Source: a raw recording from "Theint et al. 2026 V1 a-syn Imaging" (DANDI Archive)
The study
Thy1-jRGECO1a mice were injected in primary visual cortex (V1) with either alpha-synuclein pre-formed fibrils, which seed aggregates like those of Lewy body dementias, or a control solution, and imaged awake through a cranial window over the following months.

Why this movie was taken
It is one of many recordings made to compare spontaneous and visually evoked activity; it was not chosen for what it shows and may be uneventful. Mouse 1028, head-fixed, upper layers of V1, 6 months after injection; the file does not say which injection. jRGECO1a (shown in gray) brightens in neurons and their processes when they fire; it does not report aggregates. Left: fluorescence, fixed contrast. Right: same field, dF/F against each pixel's 30th percentile in the clip, black 0% to white +70%, smoothed; faint flickering grain is photon noise. By protocol, gratings in one of 8 directions appeared to the opposite eye for 1 s, with 3 s of gray screen between; onsets and directions are not in the file. The clip is an excerpt, 0 to 59.6 s, 150 frames, 0.4 s apart (4 raw frames averaged, 10 Hz). Pixels 1.1 µm. Rigidly aligned; motion in depth remains; bleaching uncorrected. View may be rotated or mirrored.

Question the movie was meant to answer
Which neurons or processes change in fluorescence during grating presentation, when, where, and how strongly?

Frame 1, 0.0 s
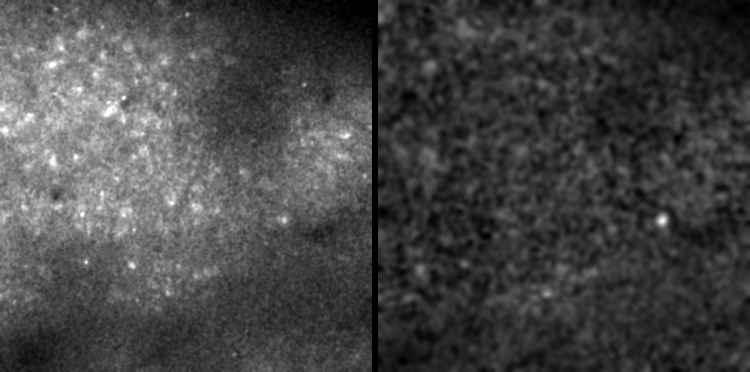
The upper layers of mouse V1 hold a dense mesh of axons and dendrites, including the apical branches of pyramidal cells, the main class that expresses jRGECO1a under Thy1. When these neurons fire, voltage-gated channels admit calcium, which binds the sensor and brightens it within tens of milliseconds; as calcium is cleared, the signal in V1 somata of these mice falls by half in only about 0.1 to 0.2 s, measured under anesthesia (PMC6181368). V1 neurons are typically tuned for orientation or direction, so each 1 s grating should recruit only some of them, on top of spontaneous firing. The study asks whether seeded alpha-synuclein alters this activity, although this animal's injection is unknown.

The labelled tissue appears as diffuse neuropil studded with dim cell bodies, some ring-like, and finer bright puncta. Some puncta may be dendrites cut across, but jRGECO1a also collects in lysosomes in these mice (PMC6181368), where in other work it stays bright at rest and responds weakly (PMC4846379). Broad dark bands between the labelled patches are probably shadows of overlying surface vessels.

The network is mostly quiet now. One compact structure beside the lower dark band stands far above its own baseline, and a second, lower in the tissue, is weakly raised near a faint diffuse streak. The strong one, about 9 µm across, is probably a soma or thick process caught during or just after firing, but a single frame cannot show its onset, exclude movement in depth, or link it to a grating.

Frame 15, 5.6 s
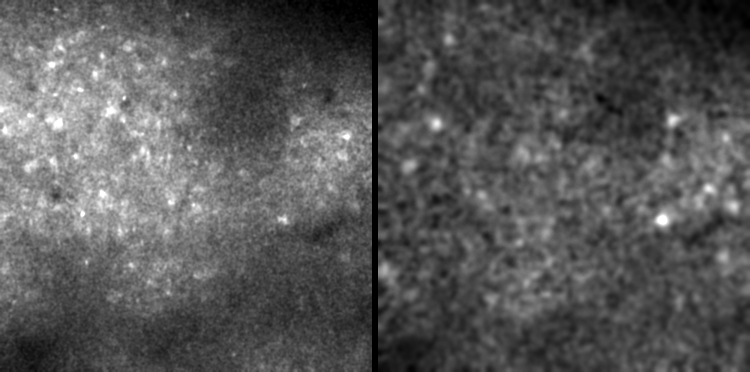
Small, changing sets of neurons are active against neuropil that stays mostly near baseline until a broad rise at 5.6 s. The structure beside the lower dark band stays active until 2.4 s, fades to near baseline by 2.8 to 4.0 s, and is strong again at 5.6 s. This on-off-on course favours repeated firing, probably a burst followed by calcium clearance. Many resting puncta hold their places and brightness, which argues against a large depth shift, though a small one could still affect so compact a structure.

Other cells join at different times: several at 2.0 s are gone by 2.8 s, and a different group appears at 3.6 s. One central structure, peaking at 0.4 s and fading by 1.2 s, returns at 4.4 to 5.2 s, about one 4 s grating cycle later. Its 14 µm width fits a cell body. Two events could match by chance, but the spacing makes it a candidate for visual drive.

At 4.8 and again at 5.6 s, several structures in the labelled patch beyond the dark band are active. The diffuse background rises by roughly 10% at 5.6 s, in the dark bands as well as the labelled mesh, so this part cannot be read simply as local neuropil input; a change in light level or slight movement could contribute. The many compact cells that stand out above it are better evidence for shared activity.

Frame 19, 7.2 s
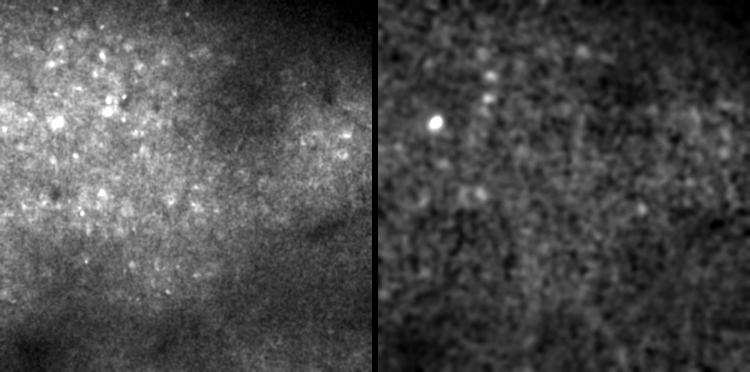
Activity has moved from the patch beyond the dark band to the main labelled field, passing between individual neurons or processes rather than sweeping the tissue. The repeatedly active structure beside the dark band fades from 5.6 s and is near baseline by 7.2 s. In the main field, a compact soma-sized structure that was already strong from 3.2 to 4.8 s and had weakened by 5.6 s jumps again at 6.0 s, then stays raised with a second peak at 6.8 s before weakening. That course fits repeated spiking, with calcium cleared between bouts.

Another structure, already active at 5.6 and 6.0 s, dips at 6.4 s and peaks at 7.2 s, probably renewed firing. Two neighbouring puncta are raised together at 6.8 and 7.2 s; they could belong to one dendrite or share input.

The far patch's neuropil rise subsides by 7.2 s, after at least two structures there brightened briefly at 6.8 s. Such staggered timing looks more like spontaneous firing than one common stimulus-locked onset, but differing response delays or small depth movements could contribute.

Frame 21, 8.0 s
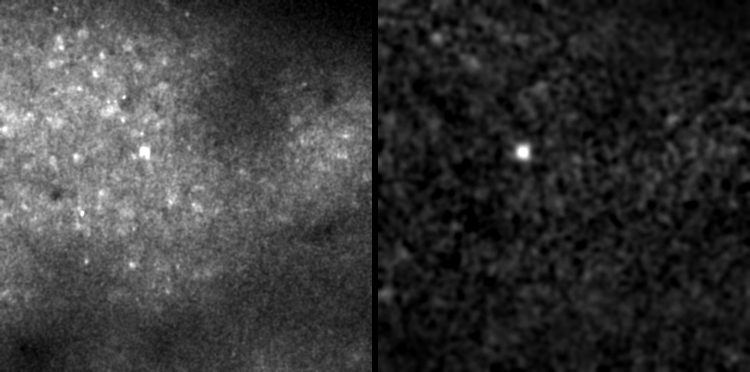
Activity hands over from one neuron or process to another while the surrounding network quiets. The structure that peaked at 7.2 s is only weakly raised at 7.6 s and at baseline by 8.0 s, as expected if its firing stopped and calcium was cleared. The neighbouring pair of puncta also falls, and one structure near the edge of the main field brightens at 7.6 s and has largely faded by 8.0 s.

By 8.0 s a central soma in the main field, near baseline at 7.6 s, has jumped far above its own baseline, probably through a burst of spikes. It lies where the central structure brightened at 0.4 and 4.8 s. A weakly raised spot lay beside it at 7.6 s, slightly offset, so that one may be a separate process. The faint elevation of 7.2 s has also gone across the field, dark bands included, so it need not mark a change in neuropil input.

This is the neuron's third strong rise, each about 4 s after the last, while its neighbours stay quiet. That favours grating drive of one responsive cell over sparse spontaneous firing, although three repeats and no stimulus record leave chance possible.

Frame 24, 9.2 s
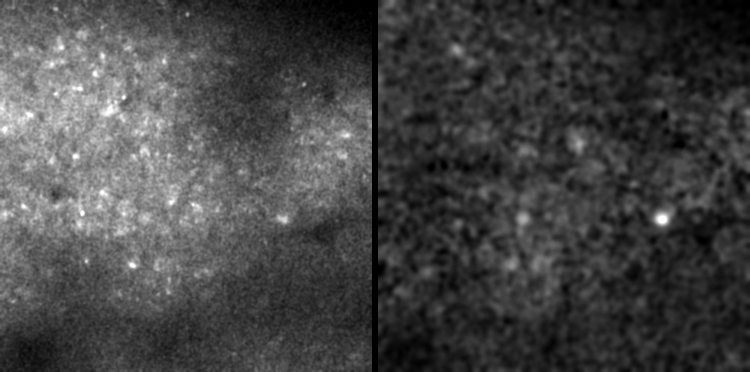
Firing passes from one strong responder to another. The central soma that jumped at 8.0 s is as bright or brighter at 8.4 s, still strong at 8.8 s and weak by 9.2 s. With a sensor that falls by half within about 0.2 s in these mice (PMC6181368), a signal sustained over three samples implies firing for about 1 s, close to the length of a grating, rather than one brief burst with slow clearance.

Before it fades, the repeatedly active structure at the lower dark band's margin starts to rise, weakly at 8.4 s, more at 8.8 s and strongly at 9.2 s. That stepwise climb suggests successive spikes, faster than calcium is cleared. Another in the main field brightens from 8.4 to 8.8 s, then fades.

At 9.2 s the background lifts modestly across the middle of the field, with several weak spots. The dark bands rise by a similar fraction, so slight movement or light level could explain as much of it as shared input. The two strong cells are clearly out of step, so they do not share one stimulus-locked onset.

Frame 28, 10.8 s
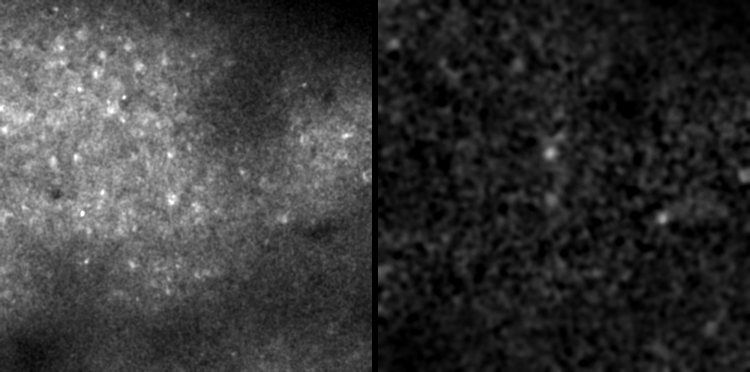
The network gives a brief cluster of activity in several neurons, then quiets. At 9.6 s a small soma low in the main field, with a bright punctum on one side, jumps far above baseline while a neighbour and a pair near the field's edge rise more weakly. By 10.0 s the strongest is less than half as high and the rest are near baseline. Their coincidence suggests shared input. A fall of this size within 0.4 s is compatible with calcium clearance, because jRGECO1a halves in about 0.1 to 0.2 s in V1 of these mice (PMC6181368), so it does not call for depth movement.

Activity then shifts to the far patch: one structure lights at 10.0 s and another at its edge peaks at 10.4 s, then fades. Both look like dim-centred rings, fitting small somata whose nuclei exclude the sensor. The structure beside the lower dark band stays raised, strong at 9.6 to 10.0 s and about half as bright at 10.4 and 10.8 s, probably through continued irregular firing. By 10.8 s neuropil is quiet and two central spots are raised. This staggering gives no clear grating onset.

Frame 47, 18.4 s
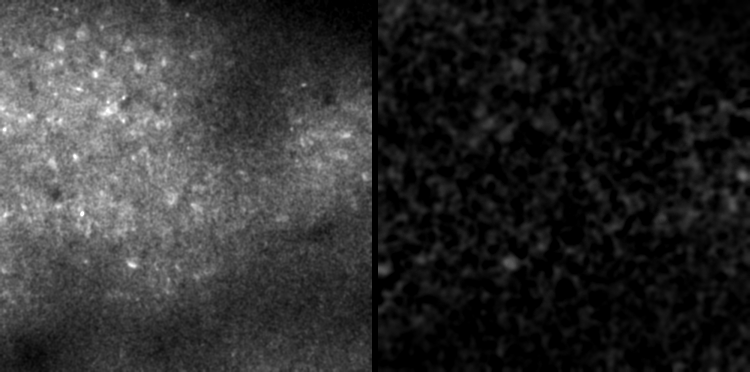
The network keeps firing sparsely, with small groups taking turns and one modest shared rise. A pair of puncta and a hazy patch at the main field's edge are raised at 12.0 s. The soma low in the tissue then fires from 13.2 to 14.0 s, strongest at 13.6 s, together with a neighbour. By 14.4 s these have faded, while at least six other scattered structures are raised over slightly lifted background. Common drive from a grating or a spontaneous event would explain this, but fewer cells stand out than at 5.6 to 6.4 s, and whole-field brightness changes could lift the background.

The central soma fires again at 12.8 s and more strongly from 16.4 to 17.2 s, peaking at 16.8 s and near baseline by 17.6 s. With its earlier rises at 0.4, 4.8 and 8.0 s, it has now responded near every 4 s multiple, which makes grating drive the best explanation for this cell.

The structure beside the lower dark band is raised in most samples but is near baseline at 14.0, 14.8 and 18.4 s. Its irregular timing does not follow the 4 s cycle, and the resting puncta around it keep their usual pattern, so repeated spontaneous bursts fit better than movement. By 18.4 s the network is quiet.

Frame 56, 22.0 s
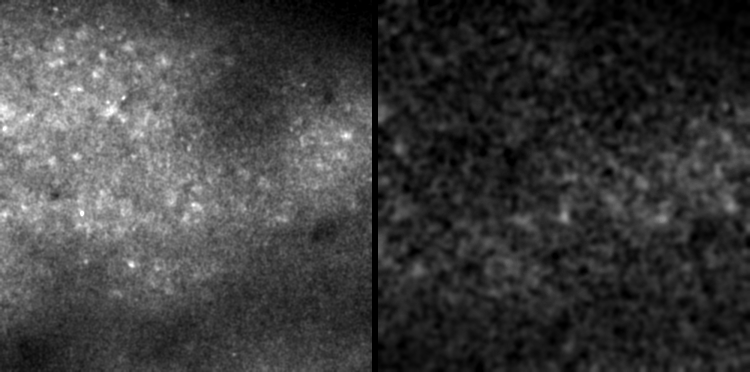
The network moves from a short local cluster, through sparse firing, to a brief whole-field rise. At 19.6 s a structure in the main field jumps above baseline, while several below it rise too, suggesting shared local input; the lowest, the small soma with a bright punctum, was already raised from 18.4 s, so they did not all start together. All are near baseline by 20.0 s, a fall that calcium clearance can produce in 0.4 s in these mice (PMC6181368).

At 20.4 s a soma in the far patch and a structure in the main field fire; the soma is still half raised at 20.8 s. The central soma that usually fires near each 4 s multiple rises only weakly between 20.0 and 20.8 s. A streak-like process at the main field's outer edge is raised at 21.6 s, when the rest is quiet.

By 22.0 s brightness lifts from the central field into the far patch, with only a few stronger spots. The lift is largest in the far patch, about 11%, but reaches 6 to 9% in the dark bands, so much of it is a whole-field change in light level or slight movement. A smaller neuropil component, from a grating or a spontaneous event, may add to it in the far patch. The resting puncta keep their usual pattern, giving no sign of a depth shift.

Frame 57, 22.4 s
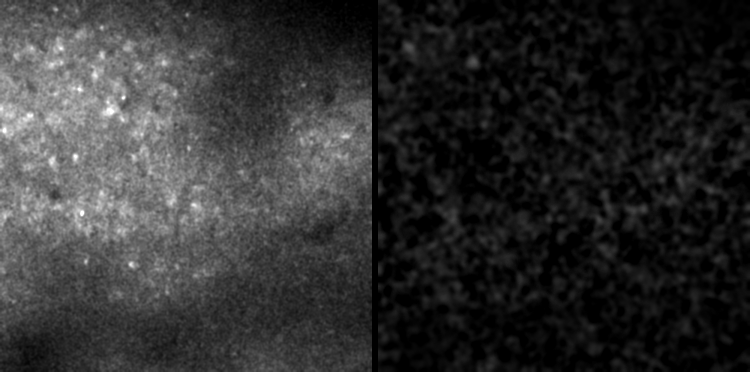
The broad rise does not last: by 22.4 s the mesh from the central field into the far patch is back near baseline, and the few stronger spots within it have gone too. A complete loss in one 0.4 s step does not by itself exclude firing, because jRGECO1a in V1 somata of these mice halves in about 0.1 to 0.2 s (PMC6181368). The more telling feature is that the dark bands fall along with the labelled mesh, which points to a whole-field change in brightness more than to neuropil alone. Resting puncta look slightly crisper now, but at 22.0 s they were no softer than usual, so a depth shift has little support. A brief volley of input to the far patch, where the rise was largest, remains possible. A grating starting at 22.0 s and driving the network throughout its 1 s is less likely, because that should have kept the neuropil raised.

Only two small spots in the upper main field are now weakly raised, perhaps sparse spontaneous firing in single neurons or processes, but too faint to call bursts.

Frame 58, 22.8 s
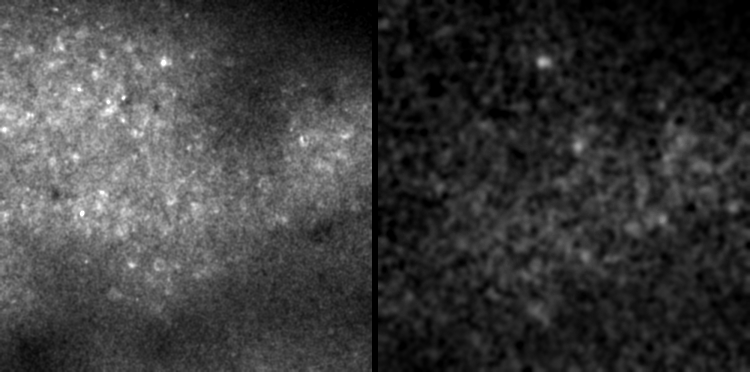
Brightness lifts again from the central field into the far patch, where a rise came and went between 22.0 and 22.4 s. The lift is about 5% in the main field, 9% in the far patch and 7% in the dark bands, so most of it is shared by the whole field. A second brief volley of input, strongest in the far patch, could add to a change in light level or slight movement. Resting puncta keep their usual pattern, which gives no support to a depth shift. Small dim-centred rings, probably somata with sensor-free nuclei, are clearer low in the field and in the far patch, and may be firing weakly.

A compact structure in the upper main field, on the side facing the dark band, stands out most and is the best candidate for a real burst. It is not the repeatedly active structure beside the lower dark band, which is only weakly raised at the same time. A few weaker spots join it in the central field and toward the far patch, while the two spots raised at 22.4 s have faded. A grating onset is possible, but sustained elevation over the next second would be needed to support it.

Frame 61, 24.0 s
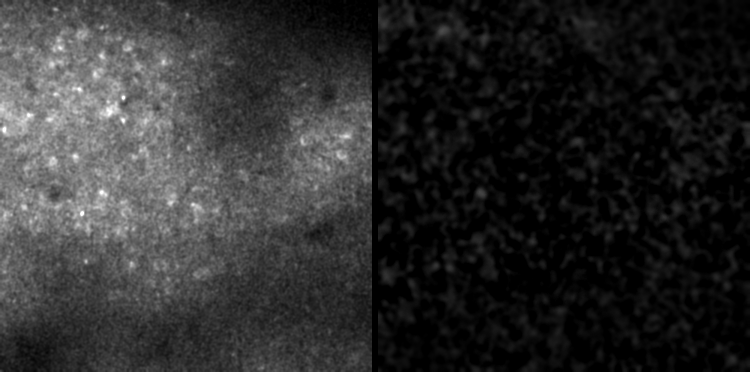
The network winds down into one of its quietest states so far. The compact structure in the upper main field is strongest at 22.8 s, weaker at 23.2 and 23.6 s and gone by 24.0 s, and a central structure fades along a similar course. Because the sensor clears within a few hundred milliseconds in these mice, such a drawn-out decline suggests firing that tapered off, strengthening the case that the upper structure truly burst.

The neuropil also subsides over several frames, lingering longest around the far patch, so part of the 22.8 s rise there was probably real synaptic or spiking activity.

During this decline, a far-patch structure, probably the ring-shaped soma nearest the dark band, and a spot at the main field's upper edge brighten at 23.2 s and largely fade by 23.6 s, suggesting brief, separate firing. The neuropil elevation was not sustained, so a grating onset at 22.8 s gains no support, although a weak or transient response remains possible.

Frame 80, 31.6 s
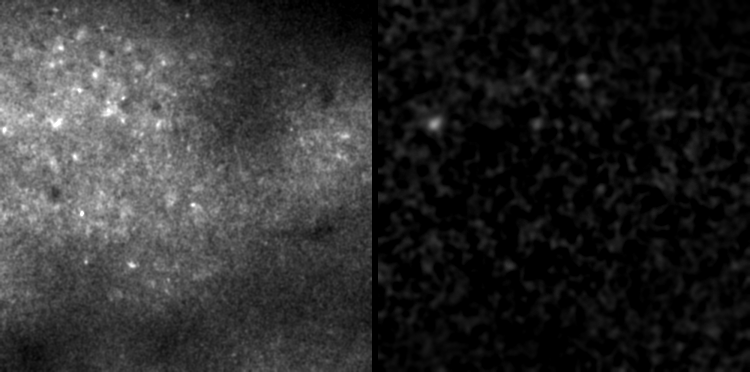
The network goes from quiet to a scattered activation, then returns to a few neurons firing in turn. The central soma fires at 24.4 to 24.8 s. At 26.4 s at least eight structures, mostly low in the main field with one near the dark band, rise over modestly lifted neuropil, as shared synaptic drive would produce. One member was already faint at 25.2 s, so not all started together; by 28.0 s nearly all have faded.

The central soma then rises again at 28.0 s, peaks at 28.4 s and is gone by 30.0 s. The structure beside the lower dark band, raised at 25.2 s, is active from 28.4 to 29.6 s. Another in the main field peaks at 30.8 s and then declines, though it is still raised at 31.6 s.

The central soma is the clearest sign of visual drive. Its rises at 0.4, 4.8, 8.0, 12.8, 16.4, 24.4 and 28.0 s all start close to multiples of the 4 s grating cycle, with only a weak rise near 20 s, and each strong one lasts about 1 s. The file gives no onsets, so the grating's phase and direction are unknown, but a cell keeping that period for 30 s is unlikely to be firing spontaneously. The broader rises near 14.4, 22 and 26.4 s fall at another phase and show no reliable locking.

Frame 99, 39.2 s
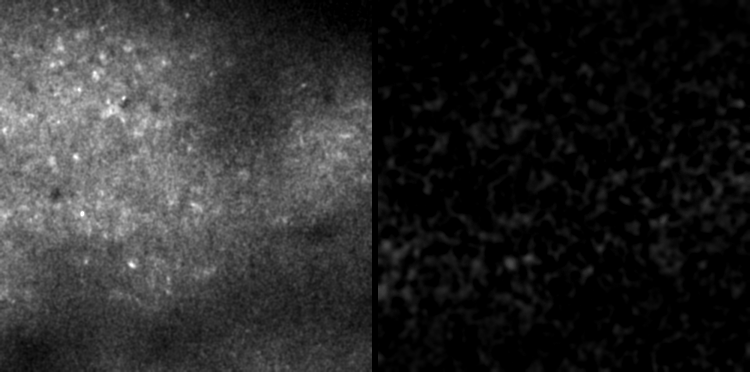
Upper-field neurons fire together, the field then dims, and firing stays sparse with one more scattered group. At 32.0 to 32.4 s about seven soma-sized structures clustered in the upper main field rise together by roughly 20 to 40% and fade over the next 0.8 s, while the rest stays quiet. Their proximity suggests locally shared input, and the timing, near a multiple of 4 s, fits a grating, although the central soma that usually marks that phase is silent.

At 32.8 s almost the whole field lies at or below baseline. Labelled mesh and dark bands drop together by 8 to 9% with resting puncta still crisp, so this is mainly a change in light level and not proof of neural silence.

At 34.0 s a far-patch edge structure is strongly active, while a ring-shaped soma low in the main field is weakly raised. After a lull at 35.2 s, a far-patch soma fires at 36.0 to 36.4 s and the central soma rises at 36.4 s. About five to seven other structures follow at 36.8 s over quiet neuropil, suggesting shared drive to selected cells. All have faded by 37.6 s. The small soma low in the main field is strong at 38.0 and 38.4 s, with the edge structure active again, and is only faintly raised at 39.2 s, fitting calcium clearance.

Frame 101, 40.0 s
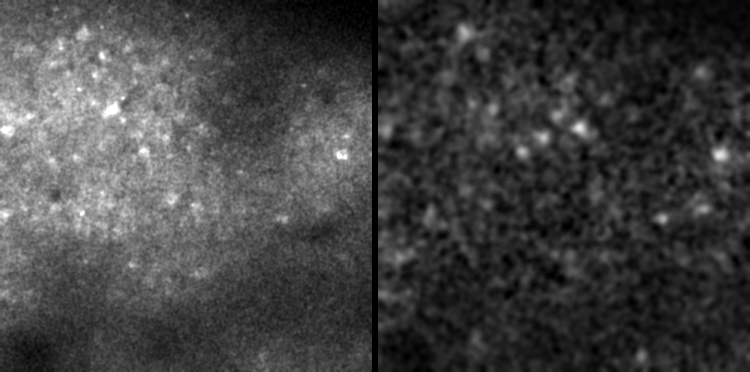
A scattered group of neurons or processes becomes active almost together after a quiet spell. At 39.6 s the network is only faintly lifted, with two small spots raised briefly at the main field's lower edge. By 40.0 s about ten structures stand above their baselines: a row of four in the main field beside the upper dark band, several in and below the far patch, and one near the upper edge. One of the row is the central soma that has fired near multiples of 4 s, so a grating may have just begun. A ring-like far-patch soma, the one farther from the dark band, is among the strongest. Such near-simultaneous recruitment suggests shared synaptic drive to selected cells, from a grating or an internal event.

Movement is a serious rival. The pattern of fine resting puncta changes over the main field, and the low punctum of 38.0 s is lost, as expected if the focal plane shifted in depth. The background lift, about 13 to 16%, also reaches the sparsely labelled dark bands, so it is not purely neuropil firing. Because jRGECO1a clears within a few hundred milliseconds in these mice (PMC6181368), fast loss alone would not distinguish movement from firing; the test is whether the cells fade while the resting puncta are still displaced, or only as they return.

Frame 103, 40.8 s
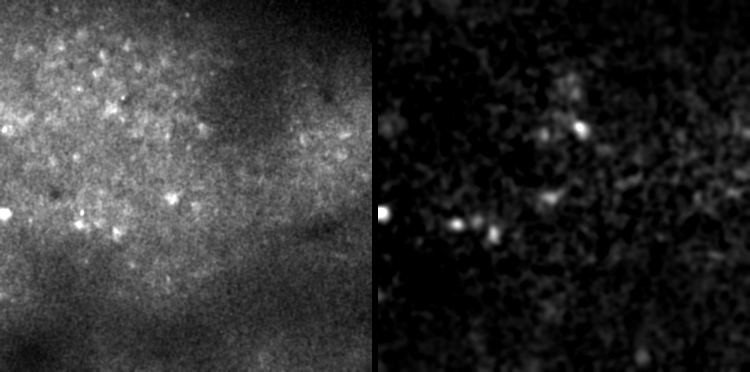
Activity narrows from a diffuse lift to a few strongly firing neurons or processes, with new ones recruited low in the main field. A structure beside the upper dark band, distinct from the repeatedly active one near the lower band, strengthens from 40.0 to 40.4 s and stays strong at 40.8 s, while its neighbour holds about level. The far-patch soma halves at each step and the upper-edge spot vanishes. The resting puncta of the main field are still displaced at 40.8 s, so the focal plane has not returned; by the test I set at 40.0 s, these cells probably fade because firing ended and calcium was cleared.

At 40.4 s, a structure at the field's outer edge jumps and another in the lower central field brightens together with a short tail, probably a cell body with an active process in the focal plane. Farther out, two soma-sized spots start weakly then and are strong by 40.8 s, joined by a third between them, suggesting accumulating spikes and perhaps shared local input. Because they appear only while the plane is displaced, a slightly different depth may have helped to reveal them.

The main field's background meanwhile falls back to baseline. Recruitment over 0.8 s could fit a grating, but the staggered onsets leave this open.

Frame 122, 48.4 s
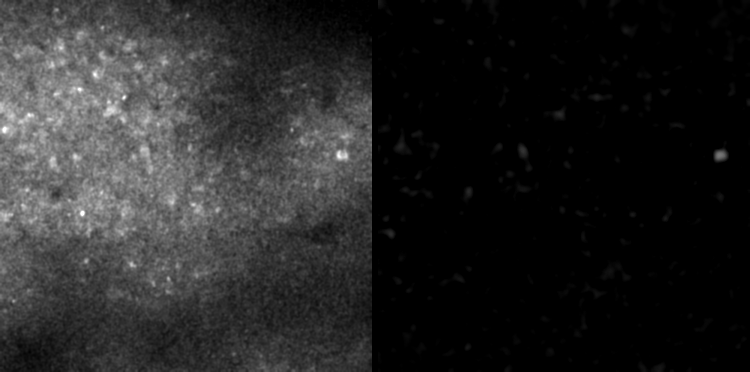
The cluster of strong firing ends within a second, and several quiet seconds follow, broken only by isolated neurons. At 41.2 s the low main-field cells are already weaker, but the far patch's ring-shaped soma nearest the dark band fires strongly, with structures at the field's outer edge and beside the lower dark band; all have fallen back by 42.0 s. The resting puncta stay displaced until about 42.0 s and then regain their usual pattern, so most of these cells faded before focus returned, as ended bursts would.

From 43.2 to 46.0 s only faint, diffuse fluctuations and one or two spots, at 44.4 s, remain. If the 4 s protocol held, a grating should have begun in this span, yet the central soma, which has usually fired near multiples of 4 s, stays at baseline around 44 s. That grating may have had an unpreferred direction, or the cell's response may simply have failed.

At 47.2 s two structures in the upper main field and the one beside the lower dark band are raised; all are gone by 48.4 s, when a dim-centred soma in the far patch stands alone. The rest lies at or below baseline even in the dark bands, by a similar 4 to 5%, so a lower light level exaggerates the silence.

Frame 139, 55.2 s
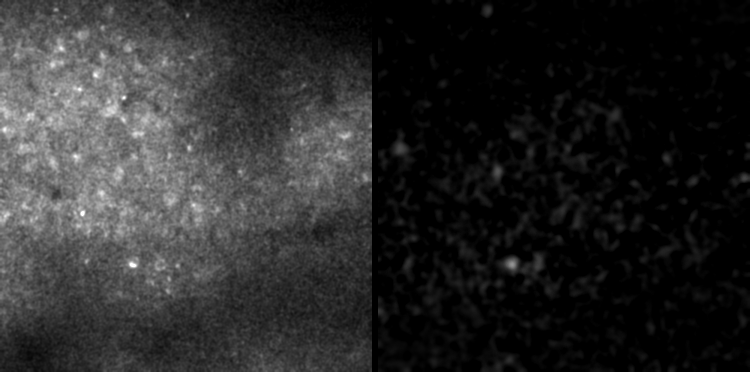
The network stays sparse, with isolated neurons firing in turn. The far-patch soma of 48.4 s is back at baseline by 49.6 s, long enough for calcium clearance. At 48.8 s the central soma and the structure beside the lower dark band are both raised. At 49.6 s the mesh lifts faintly, but the lift extends into the dark bands, so a light-level change probably contributes. One structure below the far patch and a small ring in the lower dark band stand out then, perhaps firing cells, and both fade by 50.8 s. A main-field soma fires briefly at 50.4 s, and the central soma again at 52.4 s. The central soma's events once more start close to multiples of 4 s, consistent with grating drive.

By 54.0 s a structure in the upper main field and the small soma low in it are strongly raised. The upper one is gone by 54.8 s, while the low one strengthens through 54.4 and 54.8 s and is fading at 55.2 s. A bright punctum and faint ring mark this soma at rest, and a signal held for over a second in a sensor that halves in about 0.1 to 0.2 s (PMC6181368) implies sustained firing rather than refocusing. It fires out of step with the central soma, so it could be spontaneous or driven at another phase.

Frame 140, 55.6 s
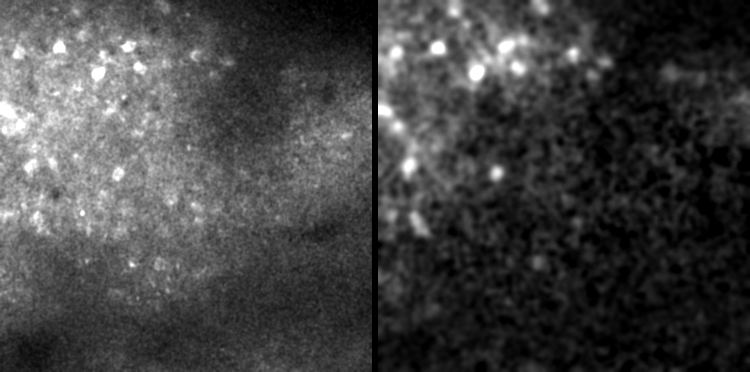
The network jumps from sparse firing to the strongest local activation so far: more than ten soma-sized structures across the upper and outer parts of the main field brighten by roughly 25 to 60% within 0.4 s, and the surrounding neuropil rises with them. The far patch stays mostly quiet, so strong input shared by a local group, from a grating or an internal event, is plausible. About half of the brightest upper cells were also active together at 32.0 to 32.4 s, so this is probably a recurring local ensemble. One central structure was already weakly raised at 55.2 s and strengthens in place. Faint streaks between some active spots and an elongated structure near the outer edge probably belong to dendrites.

Movement is a weaker rival here than at 40.0 s. Dim profiles of several of these somata were visible at rest in the same places, and outside the active region the resting puncta keep their usual pattern, so the whole plane has not shifted. Within the upper field the resting pattern does change, partly because firing cells and neuropil cover it, so a small local tilt or distortion cannot be excluded. The low punctum-bearing soma fades, as expected from calcium clearance. Gradual decay of the group in place would support firing.

